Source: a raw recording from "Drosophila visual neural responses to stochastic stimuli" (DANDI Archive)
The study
The authors image motion-detection neurons in the optic lobe of living fruit flies viewing visual stimuli. They alter ion channel expression in single cell types to ask how input timing sets the speed tuning of motion detection. T4 (light edges) and T5 (dark edges) are direction-selective; Mi4 is an inhibitory input to T4.

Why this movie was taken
It is one of many recordings comparing manipulated flies with genetic controls, not chosen for what it shows. This female carries RNAi against the calcium channel cacophony in Mi4; T4 and T5 express GCaMP6f, brighter as calcium rises. Two-photon, 930 nm excitation. Left: fluorescence, fixed contrast. Right: dF/F against each pixel's 25th percentile in this clip, -28.4% (black) to +472.7% (white), so no change is dark grey; dim pixels are damped. The clip covers 0 to 59.69 s, the first 780 of 12762 raw frames, 4 averaged per frame (about 0.31 s each, assuming 13 Hz; the series header says 3 Hz). Frames appear already motion-corrected, so black margins or jumps can occur; bleaching is uncorrected. Stripes or uniform flicker are probably stray stimulus light. Scale, orientation and stimulus timing are not recorded.

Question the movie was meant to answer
Does calcium-reporter fluorescence in T4 and T5 change during this minute, and if so where and when?

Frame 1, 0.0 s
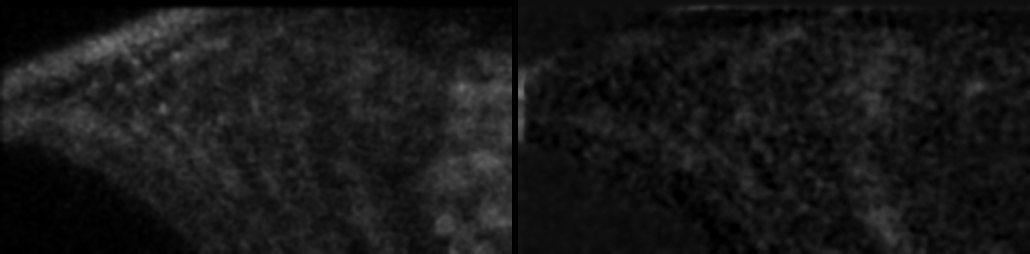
T4 and T5 are the fly's first strongly direction-selective neurons. T4 dendrites in medulla layer 10 compare neighbouring light-edge signals that arrive with different delays, and T5 dendrites do the same for dark edges in lobula layer 1 [PMC6338461]. Both send axons through the inner chiasm to the lobula plate, where four layers receive terminals tuned to four directions, and their cell bodies share the lobula plate cortex [PMC4496578]. Mi4 is an inhibitory input onto the base of the T4 dendrite and probably helps set its preferred speed. Knocking down cacophony, the calcium channel that drives transmitter release, should weaken that input, so T4 is the expected target and T5 a useful internal comparison.

That anatomy fits this field. The broad neuropil is probably lobula plate, and the rounded profiles beside it are its cortex of T4/T5 somata. The bright edge band and the paler concave margin face each other across streaks of chiasm fibres; they are probably the two dendrite layers, with the band as medulla (T4) and the margin as lobula (T5), although shape alone does not settle which is which. The neurons are near baseline, with only a weak, diffuse elevation in the neuropil near the somata. The close-up shows no distinct active terminals. Whether a stimulus is on is unknown.

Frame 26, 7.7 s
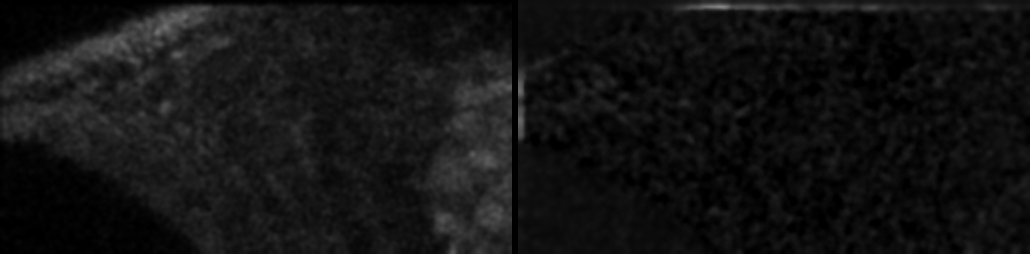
T4 and T5 give one brief shared response at the very start, then settle into quiet. At 0.3 s calcium rises in fibres along the concave margin, in the edge band and in a strip beside the presumed cell bodies; the strip is gone by 1.2 s and the fibres fade by about 2.5 s. Unlabelled tissue stays flat at this moment, so the rise is in the neurons and not light falling on the detector. GCaMP6f typically loses its signal within about a second once calcium is cleared, so the decline fits a single short calcium rise, perhaps a response to the scanning laser or the visual display switching on. A slight shift in focus could also contribute.

From about 2.5 to 7.7 s most of the neuropil sits at or just below its reference level, and the presumed somata stay steady. This quiet cannot be attributed to the Mi4 knockdown: direction-selective cells are expected to be silent without suitable motion. The bright rim at the image edges is a registration effect, not active terminals.

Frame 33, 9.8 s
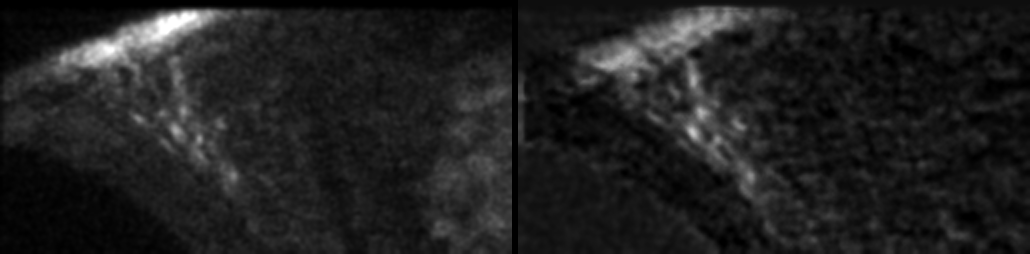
A subset of T4/T5 neurons now shows a strong calcium rise, the first sustained response of the clip. The bright edge band starts to rise by 8.3 s and is clearly active at 8.6 s, when faint streaks appear beside it. By 9.2 s these streaks and their beads are bright, and at 9.8 s the band's activity extends both toward the narrow end and away from it. The presumed somata, the concave margin and most of the broad neuropil show no comparable rise.

A weak glow starts to build at about 8.6 s, evenly across labelled and unlabelled tissue, so it is probably light from the display and suggests that the scene is getting brighter. Neurons that respond as light increases should be T4, which supports the band as T4 dendrites and the streaks as their axons with swellings, perhaps with terminals in the nearest lobula plate layer. The glow itself cannot draw these processes, and the slight shift at 9.8 s comes too late to explain the rise. If the band is T4, these T4 neurons still respond despite the Mi4 knockdown. The quiet broad region may hold layers whose cells have not yet been stimulated.

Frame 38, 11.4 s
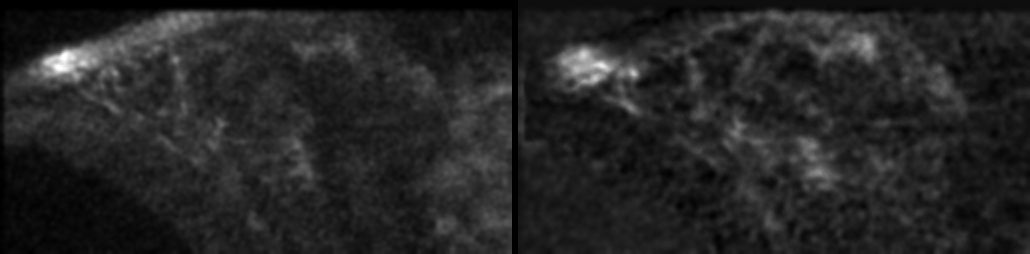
T4/T5 activity now shifts from one set of processes to others. Along the band, the stretch active at 9.8 s dims while its narrow-end tip rises from 10.5 s and is strongest by 11.1-11.4 s, so this is recruitment of new processes rather than simple decay. If the band is the T4 dendrite layer, successive T4 cells are being driven across its map of visual space, as a light edge crossing the eye would do. The glow from the display keeps rising through these seconds, which fits a scene filling gradually with light. The beaded streaks fade over about a second, fitting calcium clearance plus GCaMP6f's own decay.

A patch in the broad neuropil appears at 10.5 s and grows through 11.1 s, so activity has reached lobula plate terminals. Further patches and a curved strip beside the presumed somata appear abruptly at 11.4 s; that strip lies where the layer next to the cell-body cortex should be, though a focus shift may contribute. The concave margin and the somata show no clear matching rise.

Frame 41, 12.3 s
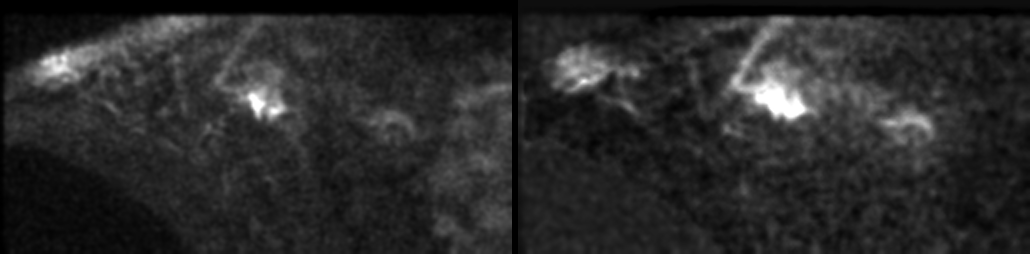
T4/T5 activity now sweeps through the lobula plate, from the upper border inward, passing from one compact arbor to the next. A patch near the upper border flares at 11.7 s and is mostly dim by 12.0 s, when a looser patch lights up deeper in. By 12.3 s a third, the strongest so far, saturates the dF/F range next to it, joined to a thin, bent process that is probably its axon or cell-body fibre. The curved strip near the presumed somata moves inward in parallel, settling by 12.0 s.

This ordered march fits an edge crossing neighbouring points of visual space, with terminals of more than one lobula plate layer reading out the same moving edge. The first patch's loss within one frame is fast for GCaMP6f, so some movement may contribute, but the fine streaks by the band stay in place. The band's tip dims only slowly, suggesting more sustained drive in those dendrites. The somata show no clear rise.

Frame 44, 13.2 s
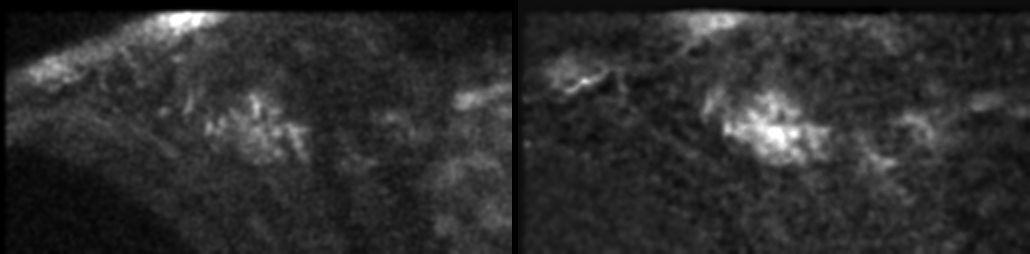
The calcium wave continues inward through the lobula plate as the central arbor hands over to its neighbours. The compact core stays saturated at 12.6 s, breaks into separate branches by 12.9 s, and by 13.2 s has become a wider, weaker mesh of fine, beaded processes centred deeper than the core. Adjacent columns' terminals are probably being recruited while the first cells' calcium clears, so the patch widens as it travels. The bent process fades by 12.9 s, before the arbor does, perhaps because a thin neurite clears calcium faster, though a change of focal plane may also have removed it.

The band's stretch away from the narrow end, which dimmed after 9.8 s, rises again at 13.2 s while the tip stays weaker. This second T4 dendrite response means that the edge's path through the band is not a simple one-way sweep, although the lobula plate wave keeps one direction. A streak at the near edge of the presumed soma cluster brightens from 12.6 s; it may be a cell body or its fibre joining in, or a new focal plane. The rounded somata still show no clear dF/F rise.

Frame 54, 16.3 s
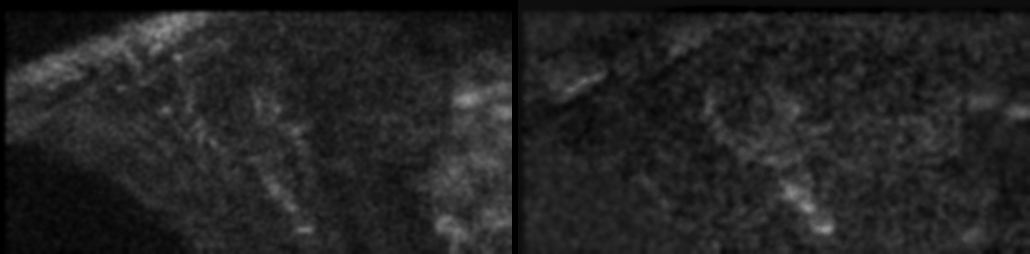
The wave reaches the deep part of the lobula plate, then subsides. As the central mesh thins at 13.8 s, a compact arbor farther from the edge band lights up, and by 14.2 s it saturates the dF/F range. A beaded, bent process runs from the band to this arbor, and both ends are active together; it is probably a T4 axon, or a few overlapping ones, carrying activity from dendrites to terminals. The glow from the display levels off at about this time, so the scene has probably finished brightening.

By 14.8 s the arbor has broken into beads, and a spot at its far end has brightened to a peak. One presumed soma rises with it: between 14.5 and 15.1 s it roughly doubles in brightness and appears ring-shaped, as expected when GCaMP6f is excluded from the nucleus, while most of the surrounding somata barely change. It is probably a cell body of a strongly driven neuron, since a focus shift should have altered its neighbours too. The band has dimmed by then. The beads lose roughly two-thirds of their rise by 16.3 s, and the process fades with them, which fits calcium clearance plus GCaMP6f decay. The concave margin shows at most a weak rise.

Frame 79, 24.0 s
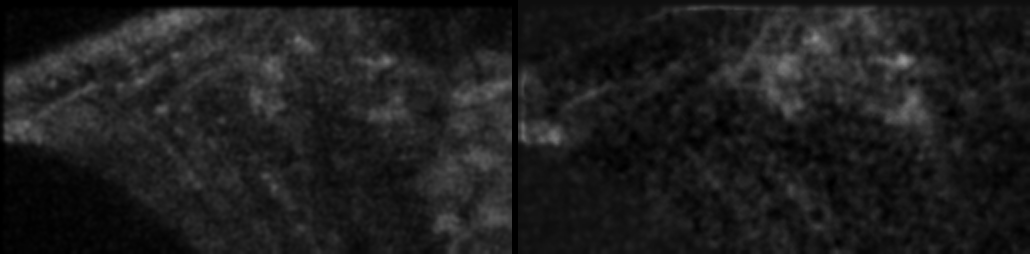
The deep T4/T5 arbor subsides, and a new activation begins as the scene starts to darken. The bent process is lost by 18.8 s; the arbor's far end holds about a third of its peak rise until then and has nearly gone by 21.5 s, so some drive or slow calcium clearance lingers there. Most of the neuropil is otherwise quiet while the glow from the display stays high, as expected if these neurons answer moving edges rather than steady light.

Meanwhile, a compact process at the upper border strengthens to a bright streak at 20.3 s, weakens by 21.5 s and is strong again at 22.8 s, so its neurons are probably driven repeatedly, though small focus changes could mimic this.

The glow falls from about 21.5 s. By 23.7-24.0 s the narrow-end tip of the concave margin brightens, while the band does not, and several arbors light up below the upper border, with the streak no longer distinct. Neurons that respond as light decreases should be T5, which supports the margin as T5 dendrites; its tip touches the registration edge, so this first rise is less certain. New fine fibres beside the band suggest that focus also shifted. The somata show no new rise.

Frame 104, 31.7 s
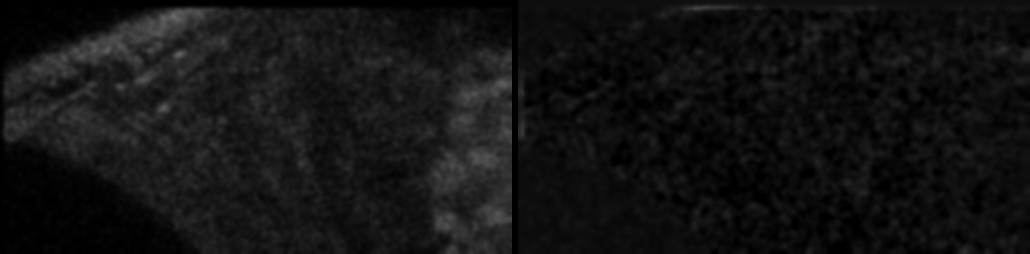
T4/T5 activity crosses two maps as one ordered sequence while the scene darkens, then stops. A compact central arbor saturates the dF/F range at 24.3-24.6 s, joined to a thin process, and has dimmed by 25.2 s as activity passes deeper; a last streak lights the deep lobula plate at 26.8 s. Along the concave margin, activity starts at the narrow-end tip and moves smoothly away from it, reaching a distinct patch at 26.2-26.5 s. At 25.5 s a thin process joins the active margin to the central neuropil, probably a T5 axon linking dendrites to terminals.

The two marches run together over about three seconds, as expected if a dark edge is read out in T5 dendrites and again in their lobula plate terminals. The direction through the plate, border to deep, is the same as at 11.7-14.5 s, so light and dark edges probably moved the same way. The band stays mostly quiet, as expected of T4 when light falls, although its narrow-end tip rises a little.

By 27.7 s the patches are nearly gone, the display's glow has reached its minimum, and T4/T5 stay near baseline through 31.7 s. The somata show no clear rise.

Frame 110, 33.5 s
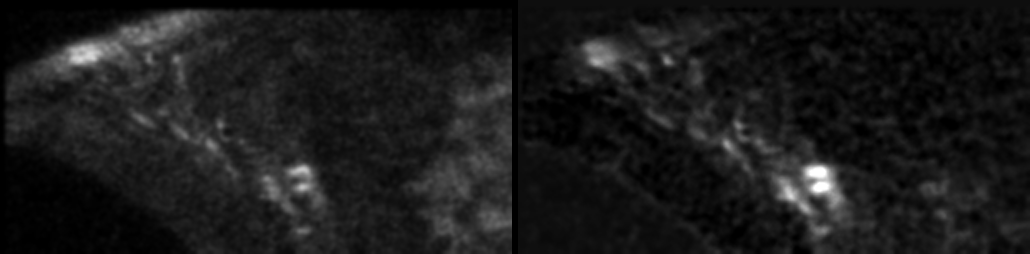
A new wave of calcium activity now recruits T4/T5 after several quiet seconds, and it runs the opposite way from the last one. It enters at the deep border of the field at 32.6 s and shifts toward the upper border through neighbouring lobula plate arbors. By 33.5 s two compact beads there saturate the dF/F range. The display's glow begins to climb again at about 33 s, so the scene is brightening, and the reversed course suggests that the edge is now travelling in the opposite direction.

The band begins to rise at 32.9 s and brightens in place, while the concave margin stays quiet. That pairing, band when light increases and margin when it decreases, is what T4 and T5 dendrites should show. Beaded processes between band and arbors fill in by 33.5 s and are probably T4 axons. The arbors' slight lead need not mean that they were excited before their dendrites, because the matching dendrites may lie outside this plane. Faint patches near the presumed somata could be focus.

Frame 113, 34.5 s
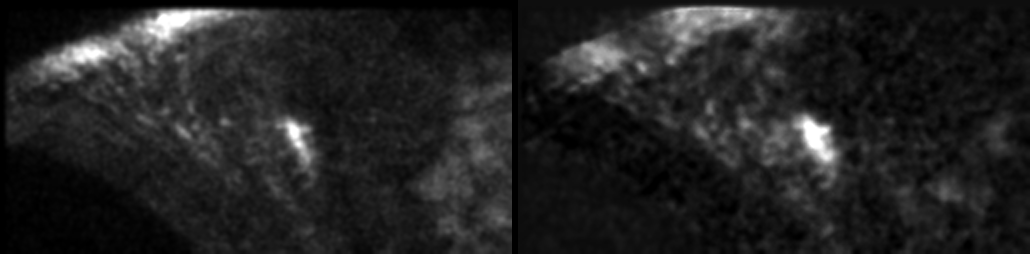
The activity wave continues through T4/T5, recruiting new processes in both regions at once. In the lobula plate, the two saturated beads merge into one short branch by 33.8 s, and by 34.2 s activity fills an elongated arbor reaching toward the upper border; its border-side half is strongest at 34.5 s as the deeper beads and their neighbours fade.

The band does not simply brighten in place, as I said last time: a second stretch, farther from the narrow end, rises from 33.8 s and becomes intense by 34.2 s, while the first stays active. T4 dendrites at two places in the map are therefore driven together as the terminals hand over in turn. A thin process joining this new stretch to beads in the neuropil lights up at 33.8 s and fades by 34.5 s; it is probably a T4 axon linking the two.

The concave margin remains quiet, as expected of T5 dendrites while the scene brightens. Faint patches among the presumed somata at 33.8-34.2 s could be weak somatic calcium, though their shifting outlines suggest focus.

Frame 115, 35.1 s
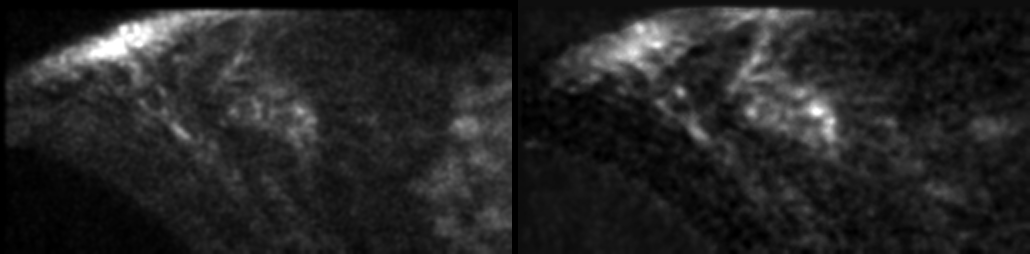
T4/T5 activity keeps moving through the lobula plate toward the upper border, widening and weakening as it goes. The saturated arbor breaks into a knot of beads by 34.8 s, and by 35.1 s it is one brighter rim of a wider mesh that lies closer to the border and extends back toward the band. As at 13.2 s, neighbouring columns are probably recruited as the first arbor's calcium clears. A thin, straight process from the upper border appears at 34.8 s and is stronger and forked by 35.1 s, probably a neurite feeding this mesh.

The band's two active stretches give way to a continuous glow, then to a peak between them. T4 dendrites are thus filled in from both sides, which is more complex than one front crossing the layer, even though the terminals keep a single direction; several direction subtypes share these dendrites, and the layer also curves through the plane. The outlines of the presumed somata and fibres also change, so a focus shift may exaggerate the spread. The concave margin remains quiet.

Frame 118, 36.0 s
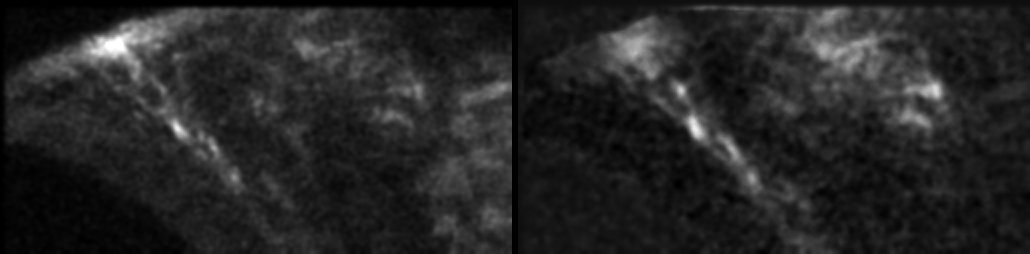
T4/T5 activity now completes its crossing to the upper border and also fills the lobula plate layer nearest the presumed somata. A faint patch there at 35.1 s becomes a strong elongated arbor by 35.7 s as the mesh turns diffuse. By 36.0 s the mesh is nearly gone, activity lies in a loose network below the upper border, and the elongated arbor has given way to two short branches. This continues the course begun at the deep border at 32.6 s, so one edge moving steadily still fits, read out in more than one layer.

The band dims, first at the narrow end, while the beaded chain beside it brightens and lengthens away from it over about a second. Spikes or passive spread along one axon would be far faster, so successive neurons are probably recruited; these beads lie where the layer next to the chiasm is expected and may be its terminals, rather than only incoming axons. A streak at the edge of the soma cluster brightens again from about 35.4 s, as it did at 12.6 s, which favours a real calcium rise in a cell body or its fibre over chance focus. Focus shifts may still sharpen some outlines.

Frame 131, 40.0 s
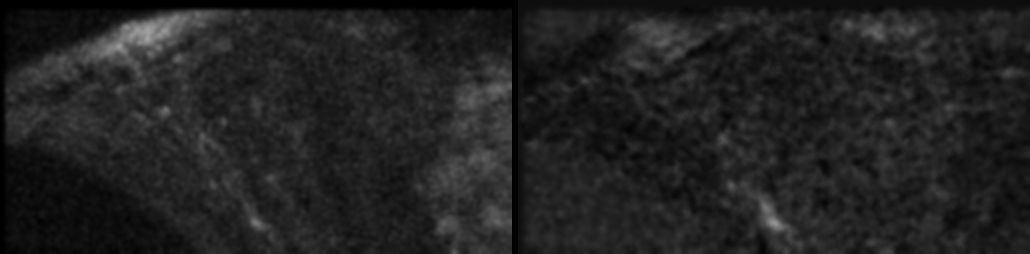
T4/T5 activity now shuts down region by region, quickly in the broad neuropil and slowly along the beaded chain. The arbors near the presumed somata break into isolated branches by 36.6 s and are nearly at baseline by 38.2 s, fitting an end of drive followed by calcium clearance and GCaMP6f decay. The chain stays strong through 37.2 s, then fades from its band-side end; its far end is still active at 39.4 s, and one bead there is brighter at 40.0 s. Continued, ordered drive of successive neurons explains this better than slow clearance alone, and it supports the chain being a retinotopic terminal layer, though a small focus shift could sharpen that bead.

The band dims, then rebounds at about 38 s while most of the broad neuropil is quiet. The display's glow makes a second steep climb at 37-38.5 s, so T4 dendrites are probably answering further brightening, with the chain as the likely output visible in this plane. Once the glow levels off, the band fades. Faint signal at the upper border at 39.4-40.0 s may be a new, weak recruitment. The concave margin and somata show no clear rise.

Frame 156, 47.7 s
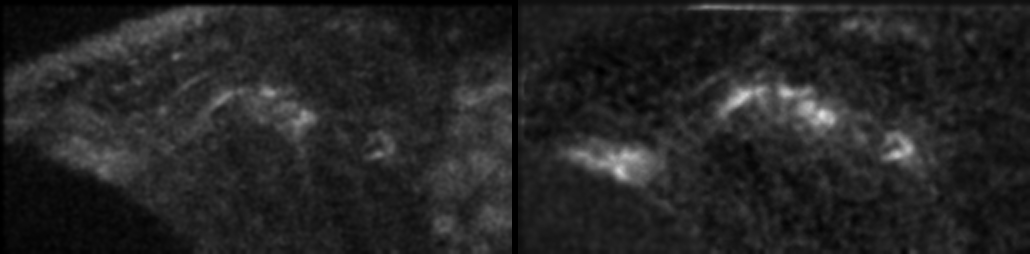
T4/T5 stay mostly near baseline while the scene is bright, then launch a new ordered activation as it darkens. The beaded chain is nearly dark by 41.2 s. The process at the upper border stays weakly active for several seconds and peaks at about 44.6 s, confirming the tentative recruitment there and suggesting prolonged or repeated drive; the band's stretch away from the narrow end also brightens briefly at 43.7-44.0 s.

At 45.2 s an arbor lights up at the deep border; by 46.5 s two more are active centrally, and by 47.7 s these have given way to an arch nearer the upper border. Meanwhile activity on the concave margin shifts toward the narrow end, and the display's glow falls from about 46 s. The band stays quiet, so this is again the T5 pattern: dendrites in the margin and terminals in the lobula plate reading out a dark edge in two retinotopic maps.

Both regions now run opposite to their 24.0-26.8 s course and in the same direction through the plate as the light-driven wave at 32.6-36 s, so the dark edge has probably reversed too. A small ring near the presumed somata is probably a curled arbor, though a nucleus-excluding soma is possible.

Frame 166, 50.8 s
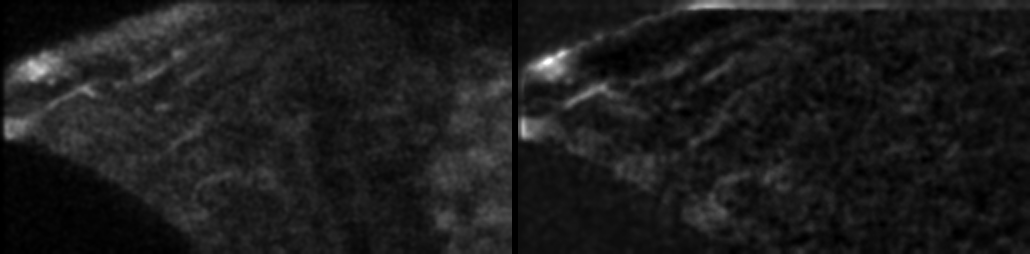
T5-like activity completes the sweep begun at 45.2 s, and a further response then starts at the narrow end. In the broad neuropil, activity passes from the arch toward the layer beside the presumed somata: the small ring gives way by 48.3 s to a neighbouring arbor, whose bead saturates the dF/F range at 48.6 s before nearly vanishing by 49.8 s. The branching, rapidly changing outline favours arbors over the nucleus-excluding soma I considered. Over the same period activity on the concave margin keeps moving toward the narrow end, strengthening the case for two ordered maps sampling one dark edge.

A thin process between margin and band appears at 49.8 s and is forked by 50.8 s, when the band's tip lights up strongly. This process is probably an axon, though new fibres elsewhere suggest focus also changed. The display's glow is then falling steeply, so a strong response in the band's tip does not fit pure T4 dendrites answering only light; neurites of T5 may run there, or these cells may respond at an edge's return. Weak signal also returns along the deeper margin and in a nearby curved arbor. The intense spot at the margin's tip touches the registration edge and is less certain.

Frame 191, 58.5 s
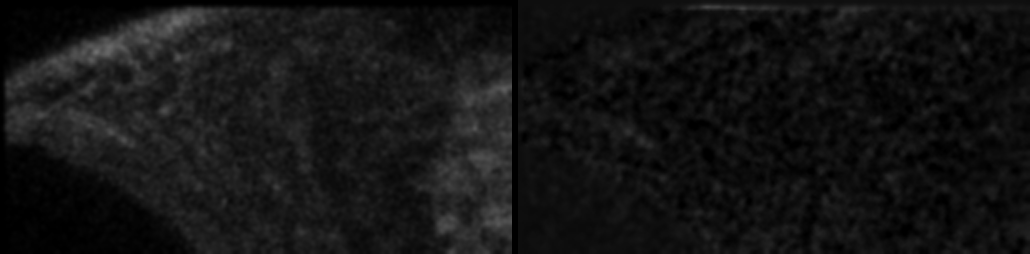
T4/T5 activity shuts down after the brief activation at 50.8 s, and the neurons then rest near baseline. The deeper concave margin and curved arbor lose most of their signal by 52.0 s, while the band's tip and the forked process fade more slowly, remain faint at 53.2 s and are at baseline by 54.8 s. This is longer than GCaMP6f decay alone, so the narrow-end neurons probably receive some lingering drive or clear calcium slowly. The forked process stays faintly visible in the fluorescence at 56.0-57.2 s, so its dimming is mainly a calcium fall rather than loss of focus. The margin's tip fades alongside the band, which makes its earlier rise somewhat more credible despite the registration edge.

The display's glow reaches its minimum by about 53 s, as it did before 8 s and at 28-32 s, so these quiet spells are probably steady dark periods between sweeps. A faint fibre beside the margin at 58.5 s barely changes dF/F and is probably focus. Whether the Mi4 knockdown alters these responses cannot be judged from this fly alone.

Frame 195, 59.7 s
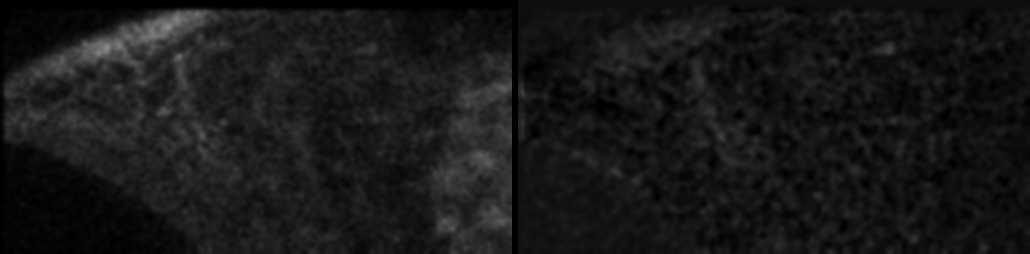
T4/T5 stay near baseline until 59.1 s, then the band begins a new activation at 59.4-59.7 s. The band brightens along much of its length by about a fifth, and a thin process running from it into the neuropil appears with one bead, the arrangement expected of T4 dendrites and an axon becoming active together. The display's glow starts to climb at about 58.5 s, as it did when the band first lit up at 8.3 s, so this is probably the onset of another light sweep. The fibre beside the concave margin disappears at the same moment and the presumed somata change outline, so some movement of the imaging plane may add to it, and the clip ends before the response develops.

Over the minute, then, T4/T5 calcium clearly rises in bouts: the band when the scene brightens, the concave margin when it darkens, and the broad neuropil in both, with activity passing in order between neighbouring arbors. One presumed soma also rose clearly at 15 s. The movie alone cannot give the exact stimulus or any effect of the Mi4 knockdown.

